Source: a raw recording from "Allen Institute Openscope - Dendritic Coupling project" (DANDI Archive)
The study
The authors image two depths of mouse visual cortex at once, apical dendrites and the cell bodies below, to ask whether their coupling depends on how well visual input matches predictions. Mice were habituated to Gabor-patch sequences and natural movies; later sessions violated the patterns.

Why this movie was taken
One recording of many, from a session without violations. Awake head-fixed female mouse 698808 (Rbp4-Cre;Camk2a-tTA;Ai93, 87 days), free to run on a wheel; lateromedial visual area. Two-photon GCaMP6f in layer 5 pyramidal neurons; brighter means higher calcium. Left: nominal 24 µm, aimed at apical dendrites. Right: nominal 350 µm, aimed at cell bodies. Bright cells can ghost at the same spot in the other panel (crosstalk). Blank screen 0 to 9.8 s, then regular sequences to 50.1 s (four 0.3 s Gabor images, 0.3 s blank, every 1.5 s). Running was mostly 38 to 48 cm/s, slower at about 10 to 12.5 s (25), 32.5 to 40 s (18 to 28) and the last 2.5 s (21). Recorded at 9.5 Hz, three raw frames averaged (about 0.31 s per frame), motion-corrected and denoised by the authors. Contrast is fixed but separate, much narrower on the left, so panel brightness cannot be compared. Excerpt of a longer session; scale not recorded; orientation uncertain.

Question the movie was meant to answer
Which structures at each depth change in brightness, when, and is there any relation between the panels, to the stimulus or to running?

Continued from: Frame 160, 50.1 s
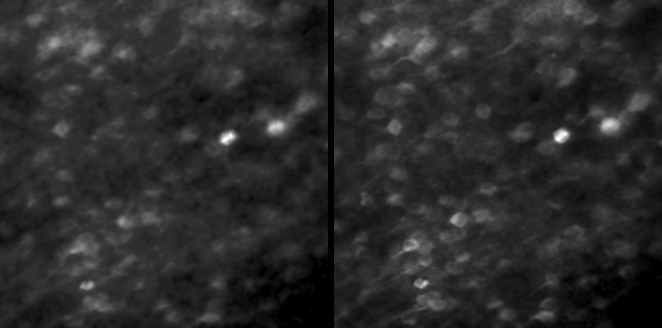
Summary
Layer 5 pyramidal neurons combine local and feedforward input near the soma with feedback input to the apical tuft, and backpropagating spikes and tuft calcium spikes can link the two ends. In this movie, deep somata fired sparsely and in turn for the first 33 s, on the blank screen and during sequences alike. Calcium usually jumped within one or two frames (0.3 to 0.6 s), as expected of bursts, then cleared over about one to several seconds. One cell burst repeatedly from 23.0 to 31.5 s. A small joint rise at 11.7 s was the exception.

About when running slowed, activity changed. Just after the 33.8 s onset, the diffuse signal between cells rose across the deep plane, cells silent until then began to fire, and several followed the sequence. The diffuse rise faded by about 41 s, as fast running resumed, but the new set of active cells persisted. Joint bursts came at 38.8 and 44.8 s. Strong bursts often filled proximal processes, probably through backpropagating spikes.

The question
The movie answers this partly. At depth, somata and some dendrites change independently (0.0, 28.1, 36.3, 44.8, 50.1 s). In the shallow plane, soma-shaped signals rise at the same positions and times (28.1, 44.8 s), so crosstalk explains most of the visible relation between panels. Tuft–soma coupling is unresolved, not excluded. In primary visual cortex, almost all tuft events are also seen in the soma, while about 40% of somatic events weaken before the tuft (PMC6974354).

The relation to the stimulus appears only late. From 33.8 s, calcium rises concentrate in the first half of the sequence in 10 of 11 sequences, against 8 of 15 earlier. A structure cut by the field's border and an upper-cluster soma each follow seven of the 11 onsets, and a close-pair soma rises 0.6 to 1 s in. None responds every time. Another session of this mouse, at rest, shows rises with the same 1.5 s rhythm.

The diffuse signal was highest during the slowest running. In other recordings each mouse visual area contains cells that fire more and cells that fire less as running speeds up (PMC8967903), so a state effect is plausible. It rests on one long episode, and responses at 44.8 s came during fast running.

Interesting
1. The 33.8 s transition may be a change of state that lets the sequence drive layer 5. About a third of the 75 or so tracked structures fired only after it and a quarter only before. The fine texture of quiet areas barely changed, and an edge cell active afterwards had already flared at 12.6 s, so a focus shift alone is unlikely. Confidence is moderate for the transition, low for its cause; pupil and running traces over many slowdowns would test it.

2. A winding process brightens beside a nearly unchanging soma (9.1, 39.1 s), and that soma later bursts without relighting it (41.3 s). It probably belongs to another neuron, though a local dendritic event is possible. Confidence is moderate that the two are separate; volumetric tracing of sparsely labelled cells would decide.

3. A compact deep spot, probably a dendrite crossing the plane, flares repeatedly in mid-sequence from 34.7 s, but its shallow match shrinks about fivefold between 35.0 and 39.1 s for a similar deep flare, and is almost gone at 46.7 s. A real superficial signal may have been mixed in at first, or denoising may suppress weak ghosts. Confidence is low; raw, crosstalk-calibrated traces would separate these.

